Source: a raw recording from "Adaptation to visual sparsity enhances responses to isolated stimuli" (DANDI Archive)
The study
The authors image genetically targeted neurons of the motion-vision pathways in the optic lobe of living, head-fixed Drosophila by two-photon microscopy while the fly views light and dark patterns. They ask whether and how these neurons adapt to stimulus sparsity, that is, whether contrast changes are rare and isolated or dense.

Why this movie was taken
It is one of many recordings, covering ON-pathway (brightening) and OFF-pathway (darkening) cell types. Here Tm3 neurons, ON-pathway medulla cells, express GCaMP6f (brighter = more calcium) in a female 2-7 days old; one optic-lobe plane. Top: fluorescence, fixed contrast, gamma 0.8. Bottom: difference from each pixel's median in this clip (grey none, white brighter, black dimmer). First minute of a 15 min recording, 0 to 59.69 s, 195 frames, each averaging 4 raw frames; times assume 13 frames/s (the file also carries a conflicting rate of 3). Background subtracted, smoothed, enlarged 2x; no bleaching correction by the preparers. Scale, stimuli and stimulus times are not recorded. Speckle is photon noise; paired black and white edges may be tissue motion, faint stripes stray stimulus light. The picture may be rotated or mirrored. The clip was not chosen for its content and may be uneventful.

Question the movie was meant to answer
Does calcium in Tm3 neurons change during the recording, and if so when, where and in which direction?

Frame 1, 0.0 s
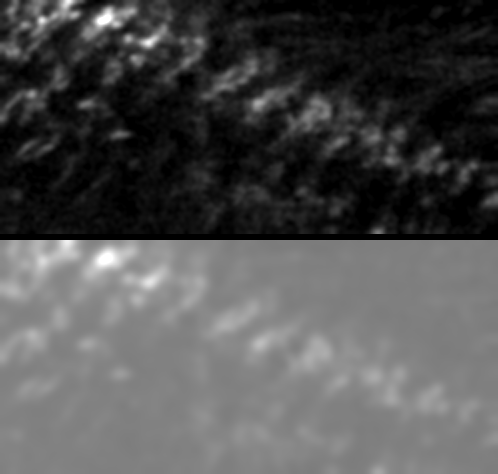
Tm3 neurons are medulla cells that help carry brightening signals into the ON motion pathway. From other work, light hyperpolarizes the lamina neuron L1, whose glutamate inhibits its targets, so Tm3 is relieved of inhibition, depolarizes and takes up calcium; GABA inputs shape the response too (PMC6845231). Each Tm3 collects input in the outer medulla, sends an axon inward, and probably releases acetylcholine in the deep medulla onto T4, the first direction-selective ON cells (PMC5435463), and also in the lobula. The medulla maps visual space, so neighbouring arbors report neighbouring points of view, but each Tm3 spans several columns and its deep processes do not match single columns (PMC5435463). The experiment asks whether this response is scaled according to how rare or dense contrast changes are.

Here the Tm3 arbors form a band of repeated patches, probably one synaptic layer, with a brighter cluster at one end and thin oblique processes beside it that may be axons or neurites. I cannot assign layers, or match each patch to one cell, from this plane alone. Nearly every arbor sits above its own median for the minute, most strongly in the bright cluster, while the surrounding tissue stays neutral. Calcium therefore probably starts high across the population, perhaps because the scanning laser or display has just come on. Bleaching over the minute could add to this difference, so the coming frames must show how fast it falls.

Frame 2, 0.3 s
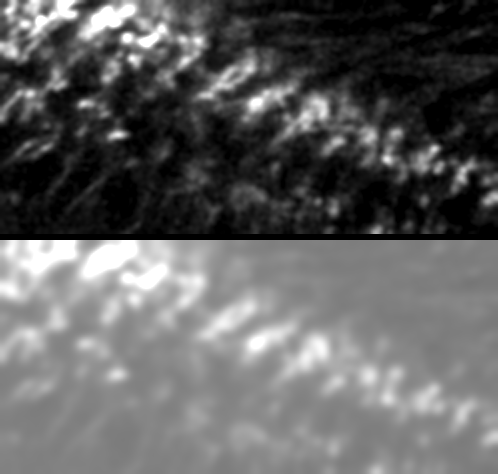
Calcium is still climbing in the Tm3 population. Within one averaged frame, arbors along the whole band brighten together, and the bright cluster gains most. I expected a fall from the starting level, but the first frame apparently caught the response on its way up. Bleaching can only dim the signal, so it cannot explain this rise.

Because columns sample different points in space, such synchrony suggests a shared drive, probably a wide brightening such as the display or scanning light switching on, which would relieve many Tm3 cells of L1's inhibition at once. A rise within about 0.3 s fits GCaMP6f, whose binding lags the voltage change. The thin processes brighten less than the arbors, as expected if calcium enters mostly at the synaptic arbors, although these processes also hold less indicator.

The arbors stay nearly in place, so a small sideways shift is not enough. Laser power still settling, or a focus shift, remains possible.

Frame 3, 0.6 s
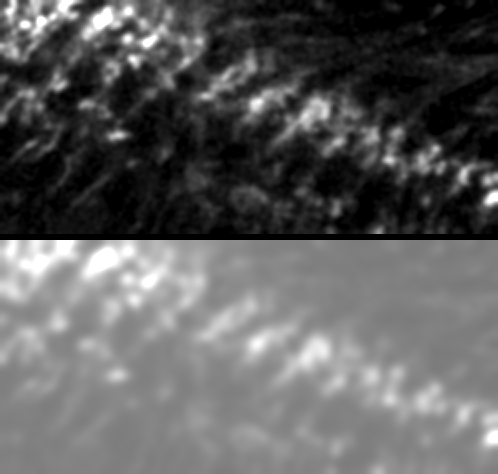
The Tm3 population no longer moves together. Calcium has begun to fall in the bright cluster, where several arbors have lost part of their excess over the median, and the mid-band arbors on the cluster side lose about a fifth of their signal, while those nearer the far end barely change. At the far end, one arbor and its close neighbour brighten clearly without changing position. The arbors still sit above their medians, so this is the start of a decline.

A fall beginning within a few hundred milliseconds fits a transient: the drive to Tm3 weakens, channels close, calcium is pumped out or buffered, and GCaMP6f releases it. Opposite changes at the two ends argue against laser settling or bleaching as the whole explanation, since either should scale all arbors alike. Because the medulla maps visual space, the end arbors may be seeing a local brightening, or responding later than the rest. A slight tilt in focus could also dim one end and brighten the other, and one frame cannot exclude it.

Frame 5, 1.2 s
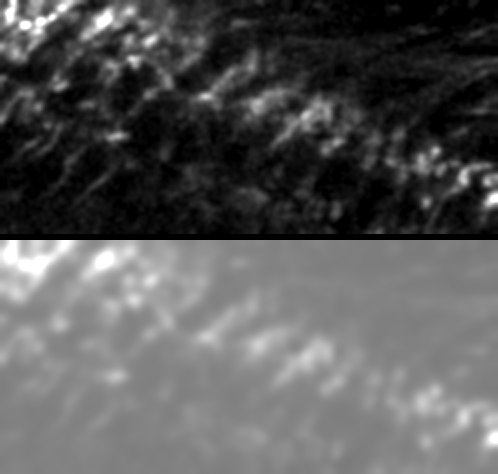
The Tm3 arbors keep losing signal, but part of this loss probably comes from tissue moving through the focal plane rather than calcium leaving the cells. Through the middle of the band and on the inner side of the bright cluster, arbors dim steadily over 0.6 s, while the cluster's outermost arbors and the end arbor stay bright. At the same time a thin neurite comes into view beside the end arbors, a small bouton-like spot near it strengthens, and faint fibres on the other side of the band sharpen.

Calcium could light up a dim neurite, but it would hardly sharpen separate fibres while neighbouring arbors fade. A slow axial drift, perhaps from brain movement or settling, explains both. This weakens my reading at 0.6 s of a local visual response at the end of the band, and makes the earlier rise less certain as calcium. A falling Tm3 response may still be superimposed, since most arbors dim yet remain above their medians.

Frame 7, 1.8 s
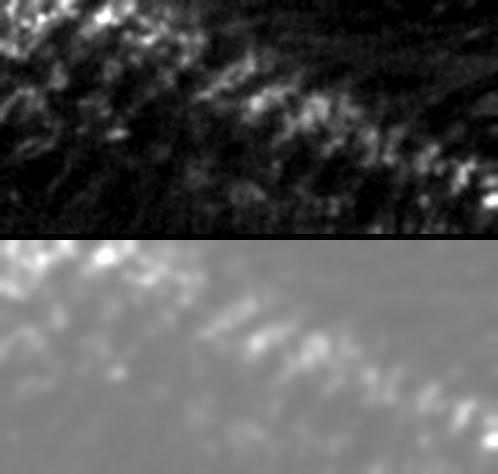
The fly's brain is probably still moving through the focal plane, so this interval says little about Tm3 calcium. The neurite beside the end arbors and the thin fibres either side of the band fade by 1.5 s and are mostly lost by 1.8 s. Meanwhile the bright cluster's beaded outer edge breaks into a different set of spots. Arbors in the middle of the band blur and dim, then return sharper and differently shaped, near their earlier brightness.

Falling calcium could dim a process, but it would not redraw arbors within 0.6 s; the blur fits averaging raw frames during a movement. In other head-fixed flies, proboscis, muscle and gut movements shift the brain this way. Fibres that appear and vanish so quickly suggest jerky or back-and-forth motion, not the slow drift I proposed at 1.2 s.

The end arbor stays bright throughout, and most arbors remain above their medians, so raised early calcium is still possible but unproven.

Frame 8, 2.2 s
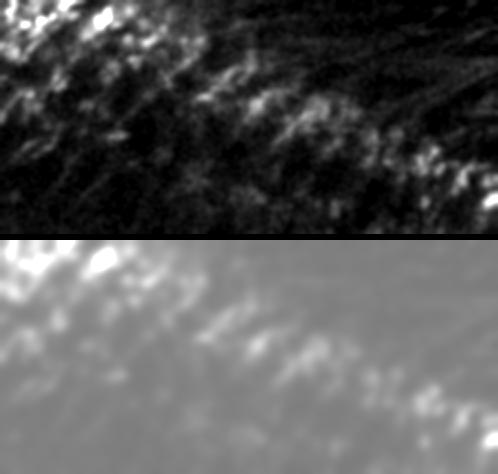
The imaged plane has probably moved again, back toward one that cuts the Tm3 fibres lengthwise, so the population has not clearly changed its activity. Thin oblique processes reappear on both sides of the band, and one now runs as a continuous line from below the bright cluster toward an isolated spot that dims slightly. Mid-band arbors become narrower and a little dimmer. Fibres lost at 1.8 s returning within 0.4 s supports the back-and-forth motion I proposed.

The bright cluster is the exception worth following. Its arbors brighten, and its brightest one grows larger and stronger while staying almost in place. Calcium entering those terminals could do this, and a local brightening in the part of visual space their columns sample would explain why mid-band arbors do not join. But the arbor also changes outline as the fibres sharpen, so more of it may simply have entered focus. A rise that outlasts the fibres' next disappearance would favour calcium.

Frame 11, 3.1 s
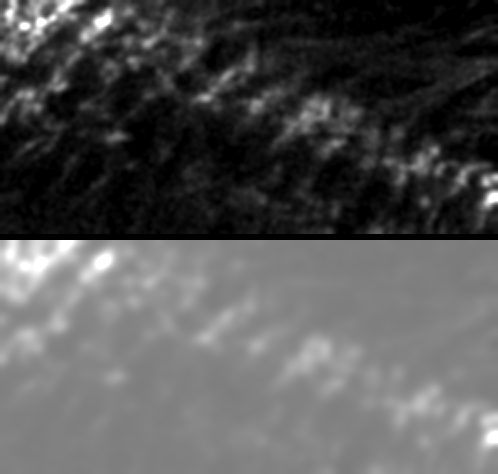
Tm3 calcium may be falling modestly in part of the population, and this is a cleaner interval to judge it because the tissue moves less. Most arbors, the isolated spot and the fibres beside the band keep their places, though small outline changes show that focus is not perfectly fixed. One mid-band arbor loses much of its signal by 2.8 s and does not recover, and the inner side of the bright cluster and the diffuse patches deep to the band also dim. Its larger mid-band neighbour largely holds, and the terminal next to the end arbor brightens slightly, so neither bleaching nor a uniform loss of drive explains the pattern. Column-by-column differences in visual input could, as could a slight tilt in focus.

The cluster's brightest arbor fails the test I set at 2.2 s: it shrinks, swells again by 2.8 s and shrinks once more, so its enlargement was probably focus or flicker rather than a sustained calcium rise. Most arbors remain above their medians, so any return to baseline is incomplete.

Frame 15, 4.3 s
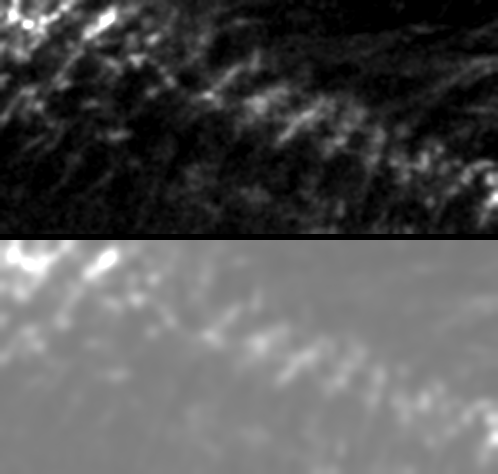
The fly's brain has probably shifted again and settled in a slightly different plane, so most of this change is tissue position rather than Tm3 activity. Through the band, arbors and the fibres beside it blur and dim by 3.7 s, then sharpen by 4.0 s with new outlines. The large mid-band arbor turns from a rounded patch into an oblique streak, probably a process now cut lengthwise, and a fibre near the end arbors returns along a more curved course. Calcium changes brightness, not the path of a fibre.

The smaller arbor beside the large one brightens at 3.4 s and stays bright through the movement, so local calcium entry is possible, though it also broadens. If this is the arbor that dimmed by 2.8 s, its recovery weakens my 3.1 s reading of a modest calcium fall.

The bright cluster and end arbor remain well above their medians, so the population shows no clear return to baseline.

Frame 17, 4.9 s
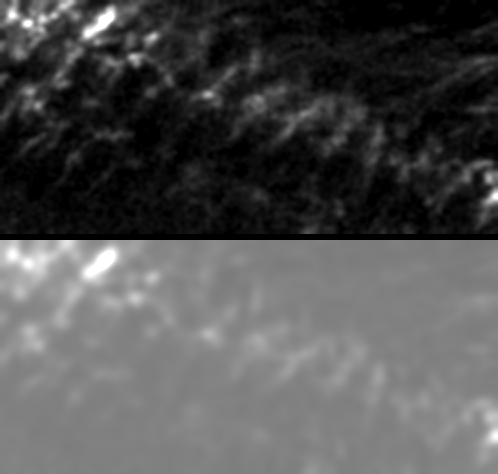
Calcium is probably falling in the mid-band Tm3 arbors, and this is the best case for a decline so far because the tissue mostly holds still. From 4.3 to 4.9 s the large oblique arbor, its neighbours and the small spots leading to the end arbors dim step by step while largely keeping their outlines, and their excess over the median shrinks. A loss over about 0.6 s fits weakening drive, calcium clearance and GCaMP6f unbinding.

Neither bleaching nor falling laser power would be so selective: the curved fibres near the end arbors barely change, the end arbor stays bright, and the bright cluster's elongated terminal gains slightly as its beaded outer edge dims. Different columns may be receiving different visual input. Fine fibres on the deep side of the band become slightly crisper, however, so a small focus shift may contribute. A mid-band recovery without changes in these fibres would favour calcium.

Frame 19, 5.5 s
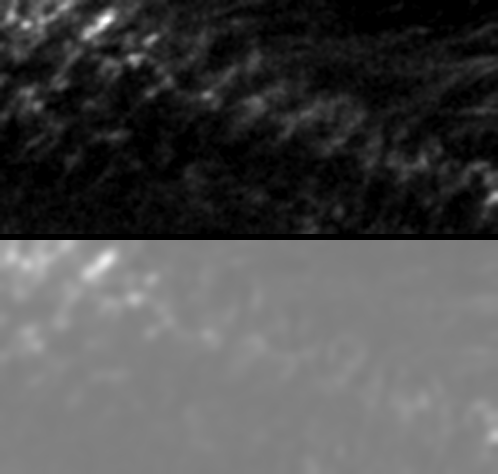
Calcium is probably falling across most of the Tm3 population, no longer mainly in the mid-band. The bright cluster, its elongated terminal and the end arbor, which resisted the decline until 4.9 s, now dim along with the mid-band arbors. The mid-band and end arbor drop by 5.2 s, while the elongated terminal falls more steadily, from about five to a little over three times its median by 5.5 s, and so stays strong. Most outlines stay in place, so sideways movement explains little.

A loss shared by so many arbors suggests that a common drive has weakened, perhaps through a wide darkening or the end of a brightening: L1 would release more glutamate and inhibit Tm3 again. The uneven timing could reflect different visual input or local calcium clearance.

The curved fibres near the end arbors persist and the small arbors leading to them weaken least, which argues against a simple fall in laser power. The fine deep fibres fade too, however, so a small focus shift remains possible. Many arbors still sit above their medians, so the decline is incomplete.

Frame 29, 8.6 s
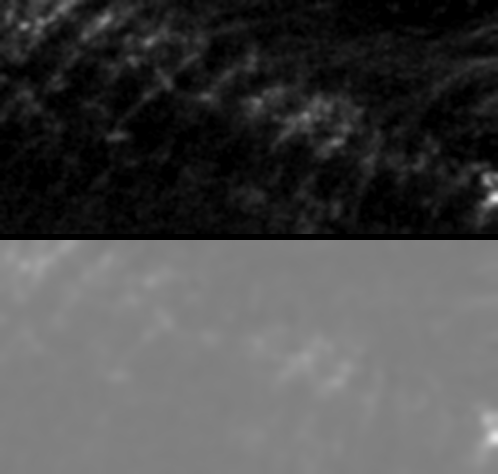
Tm3 calcium probably recovers in part before fading again, because the band reaches a low near 5.8 s and then brightens in two overlapping places. The cluster's outer arbors roughly double between 6.2 and 7.4 s, to about five times their median. Two neighbouring mid-band arbors brighten in place between 7.1 and 7.7 s, one nearly doubling, and fade by 8.0 s, as expected if they shared a brief local brightening and GCaMP6f then unbound. Bleaching cannot produce these rises, and they argue against a steady population-wide decline.

Tissue motion still competes with this reading, especially in the cluster. The elongated terminal dims and changes outline at 6.2 s, regains its earlier form at 7.1 s together with the surrounding cluster, then fades again, so a previous plane probably came back.

By 8.6 s the elongated terminal has lost most of its excess, yet the cluster's outer arbors remain about twice their median. The end arbor and its neighbour are stronger as the cluster weakens, the end arbor at about four times its median, and a thin process now reaches the isolated spot. Opposite changes could reflect different visual input, but the newly visible process points to at least some focus shift.

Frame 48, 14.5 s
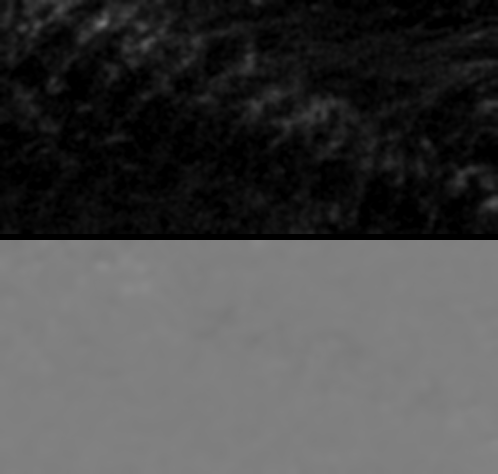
The Tm3 population has lost the excess signal it carried from the start, and nearly every arbor now sits at its median. Most of the loss is early: by 10.5 s the large mid-band arbors are level and the end arbor has lost most of its strength. Falling calcium after a sustained drive weakens would fit, whether from less light or from adaptation upstream, and it spans both ends of the band. Bleaching may add to the decline, but cannot explain the partial recovery that follows.

That recovery is modest. Mid-band arbors and the cluster's elongated terminal brighten from about 11.1 to 12.6 s, to roughly 1.5 times their medians or a little more, and then fade by 13.5 s; the isolated spot and part of the cluster peak separately near 13.2 s. Brief calcium rises are possible, but the band is redrawn and the curved fibres fade at 11.1 s, just as the first rise begins, so movement through the focal plane is at least as likely there.

This new level tells us the early state ended, not that Tm3 is silent.

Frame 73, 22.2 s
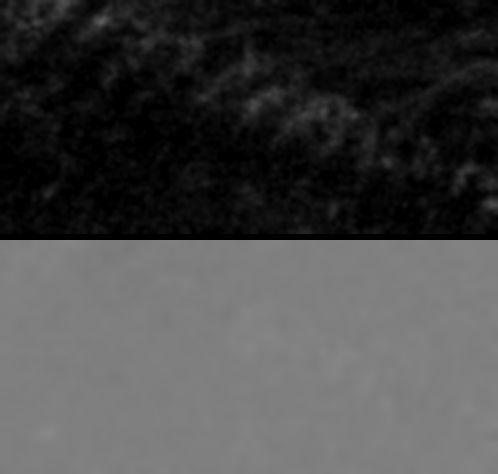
Several groups of Tm3 arbors probably take up calcium briefly, most clearly at 20.0 to 20.6 s, after a low spell. Mid-band arbors sink by 16.9 s to about two thirds of their medians, though the tissue also blurs then. At 17.8 s the cluster's elongated terminal nearly doubles and arbors toward mid-band gain about a third, and both are level again by 18.5 s. At 20.0 s the inner side of the bright cluster reaches about twice its median and the mid-band arbors about 1.7 times. At 20.3 s the chain leading to the far end joins while the mid-band already dims, and nearly all is lost by 20.9 s. The end arbors follow at 21.2 to 21.5 s, and one small mid-band arbor at 21.8 s.

Because the cluster's outer arbors and the end arbor stay near or below their medians at 20.3 s, a local brightening in part of the view fits better than a common one. GCaMP6f unbinding within about half a second fits the fall, and bleaching cannot cause the rise.

The plane does shift at 19.7 s, when the curved fibres fade. They return by 20.3 s while the inner cluster stays bright and outlines hold, so movement alone is unlikely. By 22.2 s the band is near its level for the minute. Without stimulus times, I cannot say what these cells saw.

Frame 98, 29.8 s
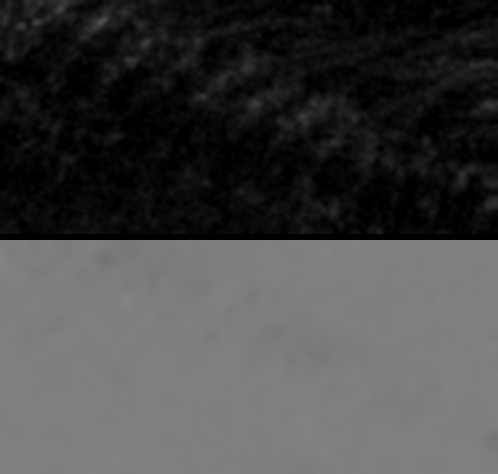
Tm3 calcium probably falls below its level for the minute in the mid-band, with one brief rise that may be a response. The mid-band arbors dim by 23.4 s, recover at 25.5 to 25.8 s to about their 22.2 s level, then fall by 27.4 s to roughly two thirds of their medians and stay near there through 29.8 s. The large mid-band arbor leads at 25.5 s; at 25.8 s the bright cluster's elongated terminal brightens most, in place, to about 1.5 times its median, and loses the gain by 26.5 s. A short shared brightening of the view could depolarize these cells together, and bleaching cannot produce the rise.

However, fibres beside the band and faint spots in the deep tissue also strengthen at 25.8 s, so sharper focus or more collected light competes with calcium. Motion clearly persists: at 23.4 s the cluster's inner side shows adjacent gains and losses.

The later low level could mean weaker drive, but slow bleaching or a focus shift would look similar. No sustained population response returns.

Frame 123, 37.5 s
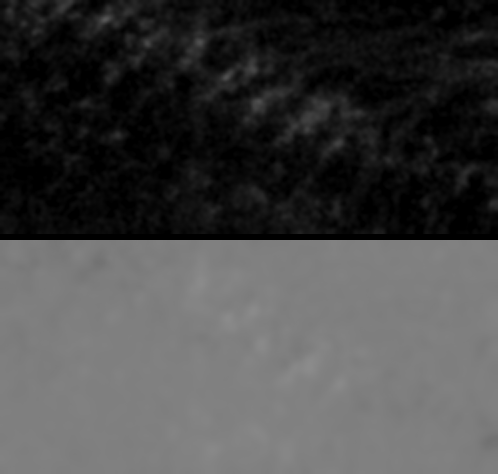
A group of Tm3 neurons probably fires a brief, strong calcium response at 32.3 s. The far-end arbors rise first, to nearly twice their medians at 31.4 s, and partly fall back. The large mid-band arbor and the chain of arbors running to the end of the band, still low at 31.1 s, start up at 32.0 s and reach about 1.9 and 2.4 times their medians at 32.3 s, when the end arbors rise again. All have lost most of this by 32.9 s. The bright cluster's outer arbors do not join and its elongated terminal gains little, and the fibres beside the band keep their outlines, so neither laser power nor simple refocusing explains it well. A brightening confined to the part of the view these arbors sample would depolarize only these cells, and the loss over about 0.6 s fits calcium clearance and GCaMP6f unbinding. The mid-band arbor does look rounder at the peak, so some movement may add to it.

The low mid-band level from 33.8 to 36.3 s, about two thirds of the median, matches that before the event, so it is not a clear undershoot. At 37.5 s the mid-band arbors rise by more than half from this level, to just above their medians, and a deep spot rises with them, without the end arbors. This is perhaps a weaker response in other cells, but outlines shift too.

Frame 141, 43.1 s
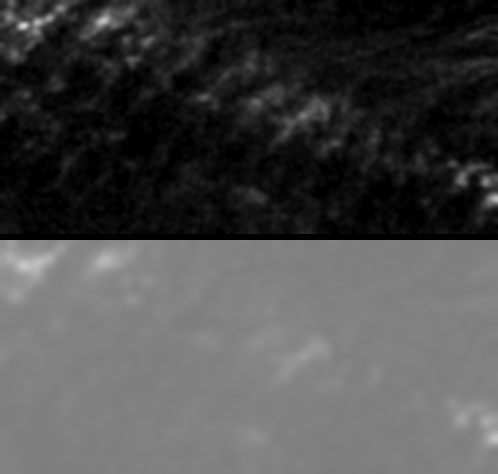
Calcium probably rises sharply across much of the Tm3 population by 43.1 s, in the broadest response since the early elevated state. The modest mid-band rise at 37.5 s had gone by 38.5 s, and the mid-band then stayed near two thirds of its median until 42.2 s. The rise is staggered: the bright cluster and its elongated terminal lead at 42.5 s, the large mid-band arbor and its neighbours follow at 42.8 s, and the end arbors jump to nearly three times their median at 43.1 s, with a deep spot rising too.

Brightening that withdraws L1's inhibition from different parts of the map in turn would fit better than one uniform step. Both ends respond most. Arbors between cluster and mid-band also gain more than half, but only to about 1.4 times their medians, while the chain leading to the end barely exceeds its own. The drive or indicator content may differ among cells. At 32.3 s the cluster stayed out, so different stimuli may recruit different cells.

The fibres beside the band and several arbor outlines also sharpen, so refocusing probably adds to the rise, though it seems too small to explain so large a gain at both ends. This recovery also shows that bleaching alone did not cause the early decline.

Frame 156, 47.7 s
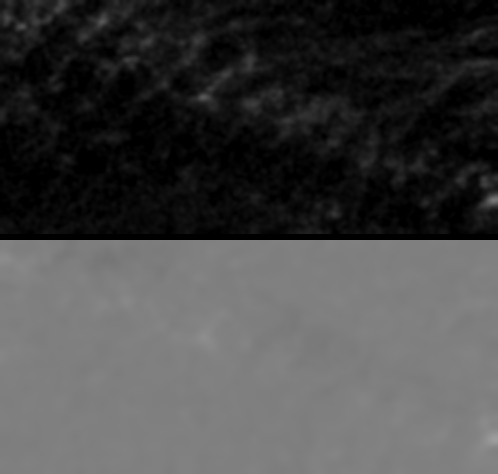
The Tm3 population stays active for about three more seconds, then mostly falls back to baseline, with different arbors peaking at different times. The end arbors hold about three times their median from 43.1 to 43.7 s, and the bright cluster peaks at 43.4 s, at about four times. At 44.3 s the inner cluster and the arbors toward mid-band peak, nearly tripling their medians, and at 44.6 s the large mid-band arbor and its smaller neighbour lead. At 45.5 s the cluster peaks again with processes beneath it, and the small arbors leading to the end join.

This order suggests a changing pattern crossing the view of these cells. Flies can also shift their retinas by muscle, moving receptive fields over a still scene (PMC10103069), so the pattern itself need not have moved. The deep spot rises and falls with the mid-band arbors, so it may be a deeper terminal of the same cells.

By 46.8 s most of the band is back near its median, fast enough for calcium clearance and GCaMP6f unbinding. The end arbor is the exception: it rises again to about 2.5 times its median at 47.1 s and is still nearly double at 47.7 s. Fibres beside the band remain visible at 47.7 s, so lost focus is unlikely to explain most of this, though some blur contributes.

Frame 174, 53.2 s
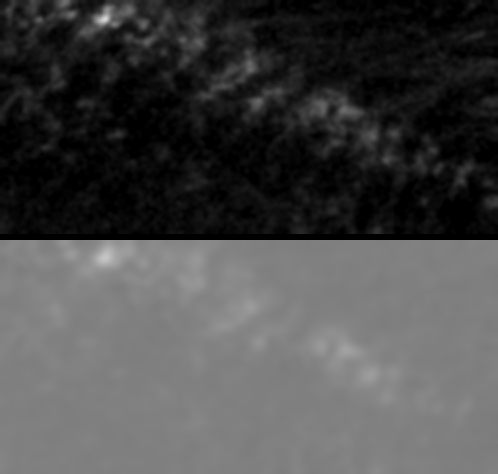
Tm3 calcium probably rises in two waves of similar overall size, one near 50 s and one by 53.2 s. The terminal at the far end, still above its median at 47.7 s, loses most of that excess by 49.2 s. Small arbors between mid-band and the end brighten at 49.5 s, and at 49.8 s the mid-band arbors, large and small, reach about 1.7 times their medians together with deep spots. At 50.2 s the mid-band is already fading as the bright cluster's elongated terminal doubles and the isolated spot nearly triples. Apart from a small rise in the chain toward the end at 51.4 s, the band is near baseline from 50.8 to 52.3 s. By 52.9 s the inner cluster, the arbors toward mid-band and those beyond it rise, and at 53.2 s the elongated terminal leads, while the end terminal stays out.

The first wave runs from the end side toward the cluster, and the second also reaches the cluster last, as expected if contrast reached different parts of the map in turn. Bleaching cannot cause either, and higher laser power should not dim the curved fibres near the end, which fade before the second wave. Their loss and the redrawn arbors at 52.6 s indicate a plane shift, so movement contributes there. Outlines also change at 50.2 s, so the cluster's gain then is less certain than the mid-band rise at 49.8 s.

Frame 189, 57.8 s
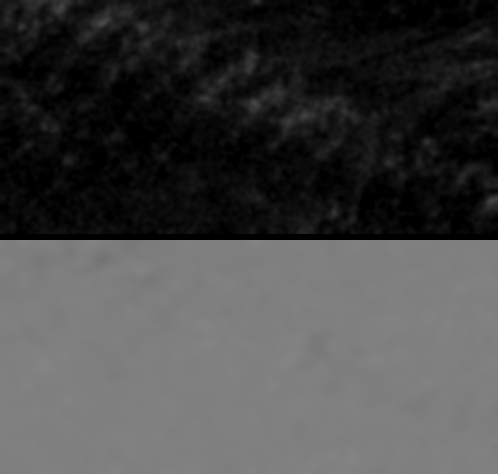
The broad Tm3 response ends at different times in different arbors, and a second, more local response follows before the population returns to baseline. The elongated terminal of the bright cluster peaks at 53.5 s, and the cluster loses most of its excess by 54.2 s while the large mid-band arbor stays high until 54.5 s. The cluster's main terminal then rebounds at 54.8 s as the mid-band falls. At 56.3 s the smaller arbor on the cluster side of the large one brightens sharply in place, and at 56.6 s it peaks at about 2.6 times its median as the large arbor, the arbors toward the cluster and some beyond mid-band join at roughly 1.5 to 1.7 times. The elongated terminal follows at 56.9 s, and most are near their medians by 57.2 s. Local contrast that spread from one part of the map to its neighbours would explain this order; calcium clearance and GCaMP6f unbinding would explain its end.

The fibres beside the band stay visible at 57.2 and 57.8 s, so lost focus alone is unlikely to explain the quiet state, although the large arbor's redrawn outline at 55.4 s indicates some movement. By 57.8 s the cluster dips slightly below its median, too little to call inhibition.

A deep spot, perhaps the one from 47.7 s, strengthens as the large arbor dims after 54.5 s and rises again with the smaller arbor at 56.3 s, so it does not simply follow the large arbor.

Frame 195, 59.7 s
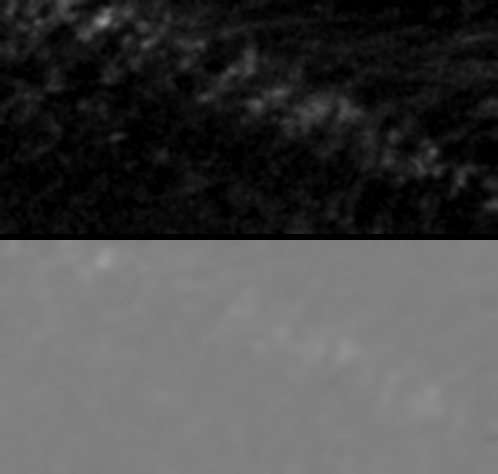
Calcium probably rises through the Tm3 band once more, beginning in the middle and reaching both ends later. At 58.2 s part of the large mid-band arbor brightens while the bright cluster still sits about a quarter to a third below its median. The arbors between it and the cluster peak at 58.5 s, at nearly twice their medians, and the cluster's main terminal and the end arbors at about 59.1 s. Most then fade, leaving a modest excess at 59.7 s.

This staggered order fits contrast reaching different cells in turn, rather than one uniform brightening. With neither stimulus nor map orientation known, I cannot tell a spreading pattern from separate local changes. Bleaching cannot cause the rise, and laser power should not stagger it. The mid-band arbor is reshaped and the curved fibres near the end dim at 58.2 s, so a plane shift coincides with the start, but the mid-band keeps its outlines fairly well as it declines.

Over the minute, Tm3 calcium probably starts high, falls by about 14.5 s, and later rises in brief episodes that differ among arbors, near 20, 32, 43 to 46, 50, 53, 56 and 59 s. Without stimulus times, these do not establish adaptation.

